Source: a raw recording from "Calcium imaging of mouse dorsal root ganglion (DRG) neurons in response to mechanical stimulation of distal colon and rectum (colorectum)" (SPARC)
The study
The authors remove mouse colorectum with its spinal nerves and T12 to S1 DRGs still connected, keep them in warm Krebs solution, and image the ganglia while stimulating the colorectum mechanically (distension, mucosal shear) and then chemically, to learn which neurons respond and where they lie.

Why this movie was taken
It is one of many recordings made to catalogue responses ganglion by ganglion, and was not selected for its content. It shows the T13 DRG of one female mouse (16.7 weeks, saline group). VGLUT2 sensory neurons express GCaMP6f (brighter when calcium rises); widefield. The stimulus, judged from the file name, is probably graded distension (steps from 15 to 60 mmHg); onset times are not recorded. Only a small share of a ganglion's neurons serve the colon. Top: fluorescence, reduced in size. Bottom: same field, aligned, each spot's rise over baseline relative to its surroundings (black none, white 4%), lightly smoothed; it hides field-wide changes, and movement, focus shifts or debris can light it up. 175 frames, 0 to 34.8 s, one in 12 kept, so brief events can be missed. Scale not recorded; the record's frame rate does not fit this file.

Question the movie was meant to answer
Do any neurons in this ganglion change their calcium signal during the recording, and if so which and when?

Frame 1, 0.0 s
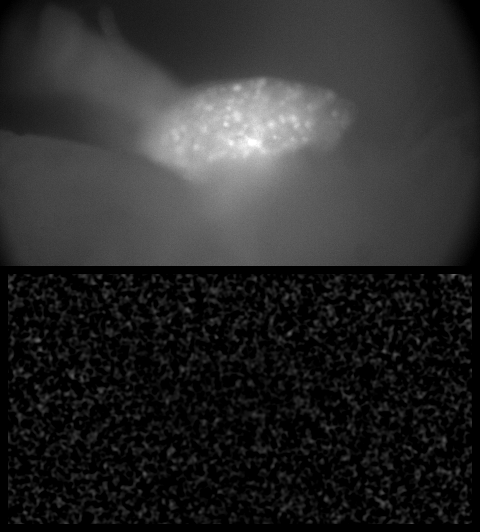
The T13 ganglion holds the cell bodies of sensory neurons whose single axon splits, one branch running out to skin, muscle or viscera and the other into the spinal cord. A minority of its neurons should supply the colorectum. When the gut wall stretches, mechanically gated channels in their endings depolarise the terminal, and spikes travel up the nerve and can invade the soma. There they open voltage-gated calcium channels, and GCaMP6f brightens as it binds the calcium that enters, then dims over roughly a second as calcium is cleared. The probable distension steps would therefore reveal colonic afferents as single somata lighting up among silent neighbours, with higher-threshold cells joining at higher pressure.

At this moment the ganglion appears to be at rest. Dozens of VGLUT2-lineage somata stand out as bright spots within the spindle-shaped ganglion, over haze from deeper cells and fibres, while the attached nerve or root is dim. Their differing brightness probably reflects sensor expression, depth and resting calcium, so a bright cell is not necessarily a firing one. The map of rises shows only fine speckle, no stronger over the ganglion than outside it, so no soma stands above its baseline yet.

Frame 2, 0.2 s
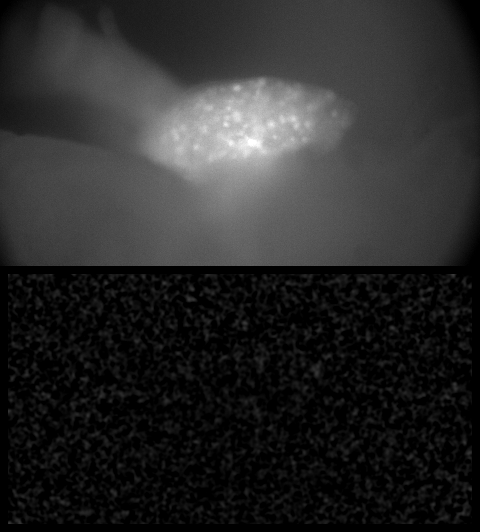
The ganglion stays at rest: no VGLUT2 neuron shows a calcium rise that can be told from noise over these 0.2 s. The same somata keep the same relative brightness, and the map of rises holds only speckle, slightly weaker than before. One faint, soma-sized smudge lies over the tapered end of the ganglion away from the thick nerve or root, but it barely exceeds the flicker elsewhere, so I would not call it a response unless it grows or persists.

GCaMP6f usually brightens within tens to a few hundred milliseconds of a spike burst, so a strongly driven soma would probably have begun to show by now. The quiet fits colonic afferents that are not yet stimulated or are below threshold, since many DRG neurons fire little without input. It does not exclude single spikes. In similar widefield recordings from mouse ganglia these gave visible somatic transients at up to about 4 spikes per second (PMC6513768), but here the smoothing and the gaps between kept frames would weaken such a brief signal.

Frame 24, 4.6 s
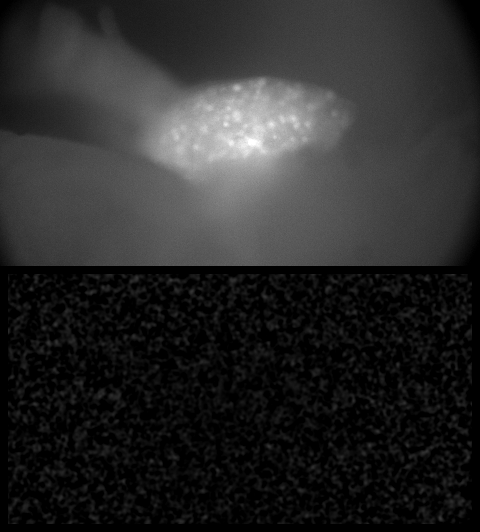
The ganglion stays quiet through 4.6 s, with no VGLUT2 neuron showing a calcium rise that holds in one place for more than a second or climbs clearly above the flicker. The faint smudge over the tapered end strengthened slightly at 0.4 to 0.6 s, by less than about 1% over its surroundings, and was gone by about 1 s. Similar weak patches come and go nearby without settling on one soma, and none remains now. A spike or two in one blurred neuron could look like this, but so could noise or slight tissue movement.

A sustained, well-driven discharge should let GCaMP6f signal build up in the soma, because calcium from successive spikes enters faster than it is cleared. Four seconds without such build-up makes strong, lasting drive of the visible neurons unlikely. The ganglion and its nerve also hold almost perfectly still, so nothing yet suggests that the gut is being inflated and pulling on its nerves. A cell firing steadily throughout could be missed, since its raised calcium would count as its baseline.

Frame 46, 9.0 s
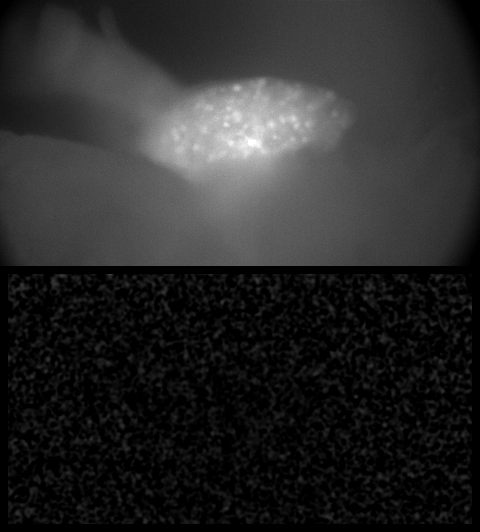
The ganglion remains silent from 4.6 to 9.0 s. No VGLUT2 neuron brightens against its neighbours, and the speckle over the somata is no stronger than over tissue outside the ganglion and never settles on one cell. At 4.8 s the attached nerve and, less so, the ganglion shift very slightly and stay displaced. That could be a first, low pressure step tugging on the nerves, but the movement is so small that it cannot be trusted alone.

The silence shows no sign of spontaneous bursting among the visible cells, which fits the saline group: in other work, uninjured sensory neurons seldom fire without input. If the gut is being stretched gently, silence is also plausible for T13. Its colonic afferents probably travel in the lumbar splanchnic nerves, and in mouse recordings from that pathway most endings lie in the mesentery and serosa, where only strong stretch excites them, with relatively few low-threshold muscular endings compared with the pelvic pathway (PMC6288476).

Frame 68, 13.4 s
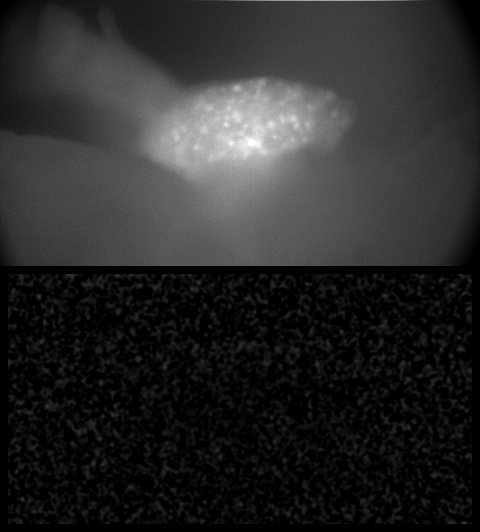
The ganglion gives no convincing response between 9.0 and 13.4 s, although it is probably being pulled. At 11.4 s the nerve or root jerks, the ganglion follows by about a thousandth of its length, and both stay displaced through 13.4 s. An inflating colorectum, still joined to these nerves, would produce such a tug, so this may be the start of a pressure step. No VGLUT2 soma brightens after it. The low-threshold stretch afferents that should fire at such an onset are therefore not evident among the visible cells.

The nearest candidate comes earlier: a faint, soma-sized patch toward the tapered end from about 9.2 to 10.6 s, gone by 11.2 s. It lies where a similar smudge appeared at 0.2 to 0.8 s, on the edge of a dim, blurred soma. Recurrence in one place and a duration of about a second could suit a few spikes in one neuron. But the rise is 1% or less, hardly above noise, and has gone before the tug, so noise or a slight focus change is at least as likely. A stronger return during a later tug would support a colonic afferent.

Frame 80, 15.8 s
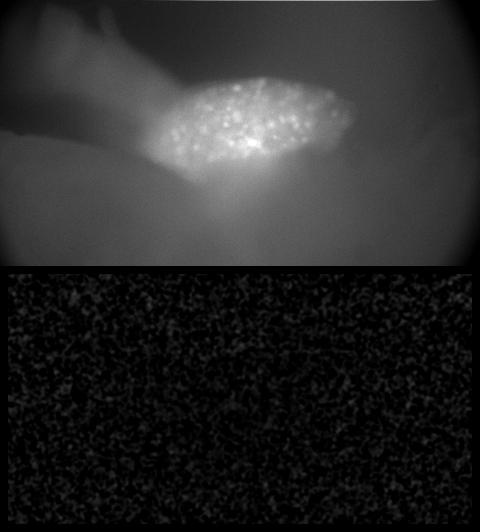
The ganglion stays quiet from 13.4 to 15.8 s while it and its nerve remain in the displaced position reached at 11.4 s. If that displacement means the gut is held stretched, a slowly adapting afferent should still be firing and its soma should stay bright. No VGLUT2 soma does so, and the flicker is no stronger over the somata than over the surrounding tissue.

The faint patch seen near the tapered end around 10 s has not come back either. That weakens the idea that it marked a slowly adapting stretch afferent, since it faded before the tug and stays dark while the tug lasts. A rapidly adapting afferent could still give one short burst when pressure changes and then fall silent until the next change, but a single signal so close to noise cannot support that reading. The visible neurons are more simply explained as below threshold or not supplying the gut.

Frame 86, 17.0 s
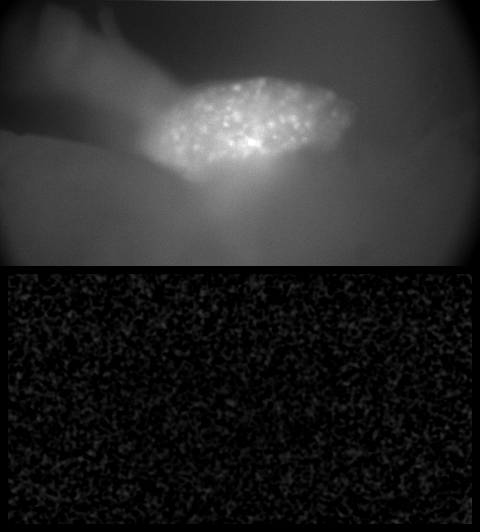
The ganglion stays silent from 15.8 to 17.0 s, even as the pull on it seems to be released. At about 16.0 s the ganglion and nerve slip back, having stayed displaced for nearly 5 s. Related experiments held each distension step for 5 s (PMC6513768), so this was probably one such step ending. No VGLUT2 neuron brightens or dims at the release, and no speck in the map of rises stays on one soma from one moment to the next.

The faint flicker is, if anything, a little weaker over the brightest part of the ganglion than over the dim tissue around it, as expected of camera noise, which is proportionally smaller where there is more light. That makes a missed strong response among the superficial, in-focus somata less likely, since a burst of spikes should keep GCaMP6f bright for several tenths of a second. Deeper neurons are a different matter: out-of-focus haze adds to their baseline and could shrink a real calcium rise to below the noise. The silence speaks mainly for the visible surface cells, which are probably below threshold or not colonic afferents.

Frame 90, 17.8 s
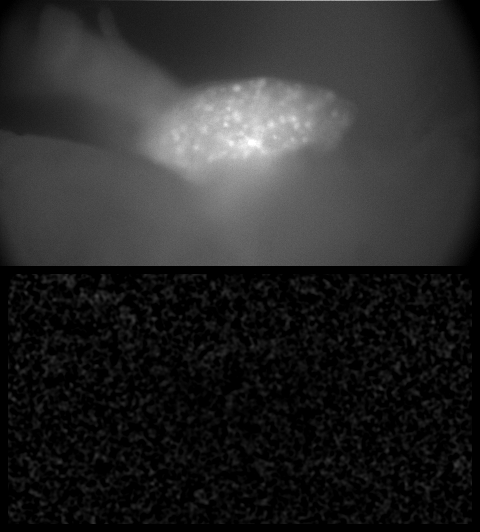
The ganglion is tugged again at 17.8 s, and its neurons remain silent: no VGLUT2 soma shows a calcium rise that stands out from the flicker between 17.0 and 17.8 s. A loose, faint band of signal appears at this moment along the edge of the thick nerve or root and the thin strand beside it. The nerve jerks in that same frame and the ganglion shifts with it, so the band marks movement of a tissue edge.

Sensory axons there should also carry GCaMP6f, so a volley of spikes could in principle brighten them, but the simultaneous jerk explains the band without one. The jerk follows the one at 11.4 s by 6.4 s. Recordings of graded distension from S1 and L6 ganglia in this dataset move in the same rhythm, shifting about every 6.5 s and holding for about 5 s. This is therefore probably the start of another pressure step, although the pressure itself is not recorded.

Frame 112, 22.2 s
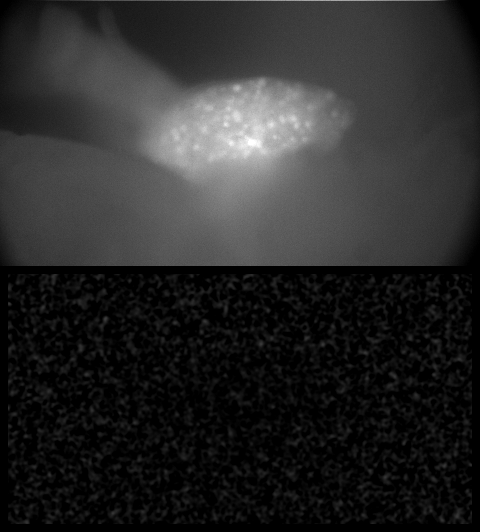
The ganglion stays silent from 17.8 to 22.2 s while it remains in its displaced position, so the gut is probably being held stretched for most of this time. No VGLUT2 neuron shows a calcium rise above the flicker, either at the onset or during the hold. The faint band along the nerve or root is gone by 18.6 s, as expected once the moving edge has settled, and no soma lights up after it.

The silence need not mean that T13 lacks colonic neurons. In mouse tracing from the distal colon, labelled cells lie mainly in L6, with far fewer in S1 and from T13 to L1 (PMC11263295). T13 should therefore hold only a handful, among many cells serving skin and muscle of the trunk, which a gut stimulus should not excite. Those few may lie too deep to see, need higher pressure, or respond to other stimuli.

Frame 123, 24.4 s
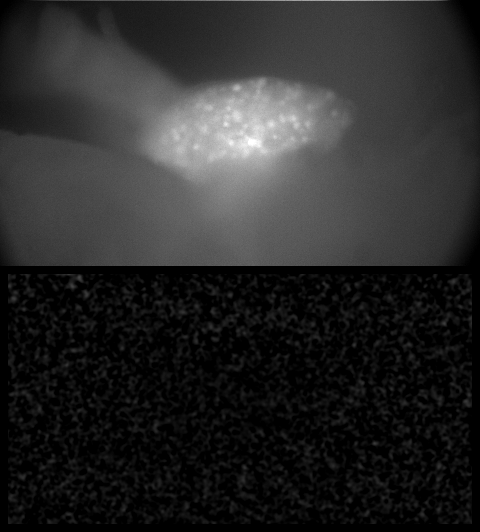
The ganglion remains silent from 22.2 to 24.4 s, through what are probably the end of one distension step and the start of the next. The tissue slips back at about 22.6 s and is pulled again at 24.2 to 24.4 s, in the rhythm set by the earlier tugs. No VGLUT2 neuron shows a calcium rise that stays on one soma or exceeds the flicker. A brighter speck near the far end of the thick nerve or root, strongest at 24.2 s and still present at 24.4 s, lies away from the cell bodies and coincides with the new pull, so it is probably the nerve moving.

The lack of paired or clustered rises is also informative. Sensory neurons make few if any synapses on each other within the ganglion, so each should light up only when its own axon is driven. In other work, injury or colonic inflammation strengthens gap-junction coupling through the satellite glia (PMC4602093), which can help neighbouring neurons fire together. No such group activity appears here, as expected in a saline animal, although without any active cell to spread from, coupling is not really tested.

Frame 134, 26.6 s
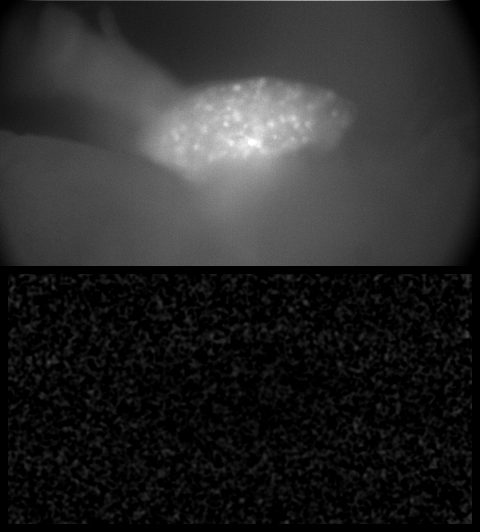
The ganglion stays silent from 24.4 to 26.6 s while it is held in a new displaced position, probably with the gut stretched again. No VGLUT2 neuron shows a calcium rise that stays on one soma or exceeds the flicker, which remains weakest over the brightest cell bodies. The speck near the far end of the nerve or root fades as the tissue settles, which supports reading it as movement.

A silent soma is not quite proof of a silent axon. In these neurons the soma sits on a side branch, so a spike from the gut can pass the axon's T-junction toward the spinal cord without fully invading the cell body. In other work, conduction past this junction is reliable below about 5 to 10 spikes per second and fails mainly at faster rates (PMC4686302). Sustained drive would probably still push enough spikes into a soma to raise its calcium, so this could hide a few spikes but is unlikely to explain silence in all the visible cells.

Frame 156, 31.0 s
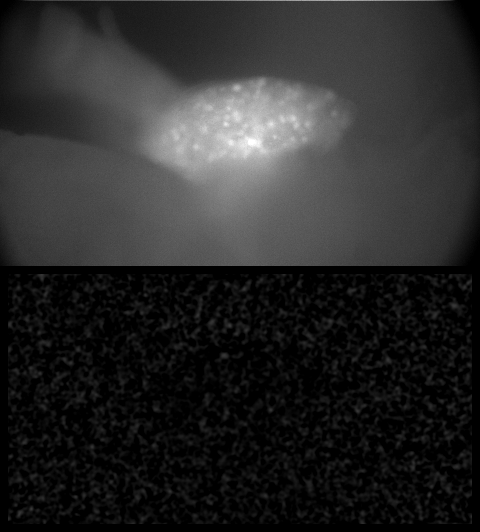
The ganglion stays silent from 26.6 to 31.0 s, with no VGLUT2 neuron showing a calcium rise that persists on one soma. The tissue slips back at about 29.2 s, nearly 5 s after the last pull, so another distension step has probably ended without a visible response. At 31.0 s a faint, roughly soma-sized speck appears at the ganglion's upper margin, over a cell body. The rise is about 1% or less, within the noise of other cells, and comes almost 2 s after the release, so it is probably noise. A real burst beginning now should brighten further or fade over the next several tenths of a second in the same soma.

Some colonic neurons could be present yet unable to answer stretch. In mouse recordings, a substantial share of colonic afferents, about a third in the lumbar splanchnic pathway, are mechanically insensitive and can become responsive after exposure to inflammatory mediators (PMC6288476). In a saline animal such cells should probably stay quiet, but this silence cannot distinguish them from neurons that supply other tissues.

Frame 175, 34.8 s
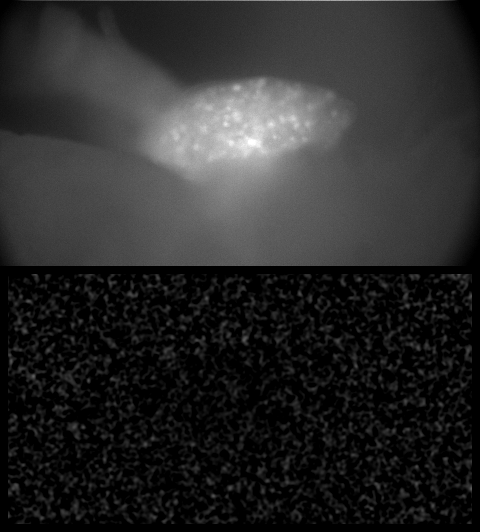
The ganglion ends the recording as quiet as it began: from 31.0 to 34.8 s, no VGLUT2 neuron shows a calcium rise that stays on one soma, and the tissue is not tugged again. The speck near the upper margin is gone by 31.6 s, which supports noise over a burst. At 34.8 s the speckle strengthens everywhere, including tissue outside the ganglion, so it is not neuronal firing; smoothing over fewer frames at the end of the recording would probably explain it.

Over these 34.8 s, then, the ganglion was probably carried through a series of distension steps, and no visible neuron gave a convincing response. A rise of about 3% in one of the clear somata would have stood out; brief, weak or deep activity could be missed. The somata also keep their relative brightness, with no sign of the calcium overload expected in badly injured cells. That is not proof of excitability, since nothing here shows that these neurons or their path to the gut can still respond. A response in this ganglion to shear, chemical stimulation or direct depolarisation would make the silence more meaningful.

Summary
T13 sensory neurons send one axon branch to the periphery and one to the spinal cord. If gut stretch excites a colonic afferent, spikes can invade its soma, open voltage-gated calcium channels and brighten GCaMP6f, marking that cell among neighbours that mostly serve other tissues.

That did not visibly happen here, although the gut was probably stretched. The ganglion and nerve were tugged at 11.4, 17.8 and 24.4 s and released at about 16.0, 22.6 and 29.2 s, after a fainter shift at 4.8 s. Each shift was at most about a thousandth of the ganglion's length, but the rhythm matches the 5 s distension steps used in related work (PMC6513768) and the movement in S1 and L6 distension recordings of this dataset. No soma brightened with any of them. A faint patch near the tapered end (0.2 to 0.8 s and again 9.2 to 10.6 s) and a speck near the upper margin (31.0 s) reached only about 1%, did not line up with the tugs and are probably noise. The band and speck along the nerve or root (17.8 and 24.2 to 24.4 s) mark the nerve moving as it was pulled. The visible neurons were probably below threshold, mechanically insensitive or not colonic, and the movie cannot tell which.

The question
No visible neuron shows a convincing calcium change at any time. The movie answers the question partly. It argues against strong responses in the clear, in-focus somata, of which there are nearly 60: a transient of 3% would have been found almost always and one of 2% usually, whereas 1% would mostly be missed. No soma changed by more than about 0.4% between tugged and released periods. It cannot exclude brief events between the kept frames, weak or deep responses, firing that was steady throughout, or a change shared by the whole field, which the map hides. Pressure was not recorded and the movie has no positive control, so it does not show that T13 lacks responsive neurons. In another recording of this ganglion, one soma rose by nearly 4% for about 3 s, so such a response can be seen in this preparation. The labelled times are uncertain because the recorded frame rate does not fit the file, but tugs lasting nearly 5 s suggest they are about right.

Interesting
1. Resting brightness differs strongly between somata, with the brightest group near one margin of the ganglion, and the differences last throughout. They probably reflect sensor expression, depth or crowding, but higher resting calcium is possible. I am sure of the pattern, not its cause, and the brightest spot is clipped in the displayed image. Ratiometric or lifetime calcium imaging, with confocal sectioning and staining for subtype markers, could separate these.

2. The tissue moves in probable step with distension, yet the neurons stay silent. I am fairly sure of the rhythm and moderately sure that pressure causes it. Silence through all the steps would fit a ganglion with few colonic cells, or a path to the gut that cannot respond. Logged pressure, and a final nerve stimulation or high potassium, would test this.

3. The patch near the tapered end appears twice in one place, for about a second each time, so it could be a weakly active, blurred neuron. I think this unlikely, because it is near noise and precedes the clear tugs. Traces from that spot at full frame rate, focused on it and with movement correction, would show whether it has the shape of a calcium transient.

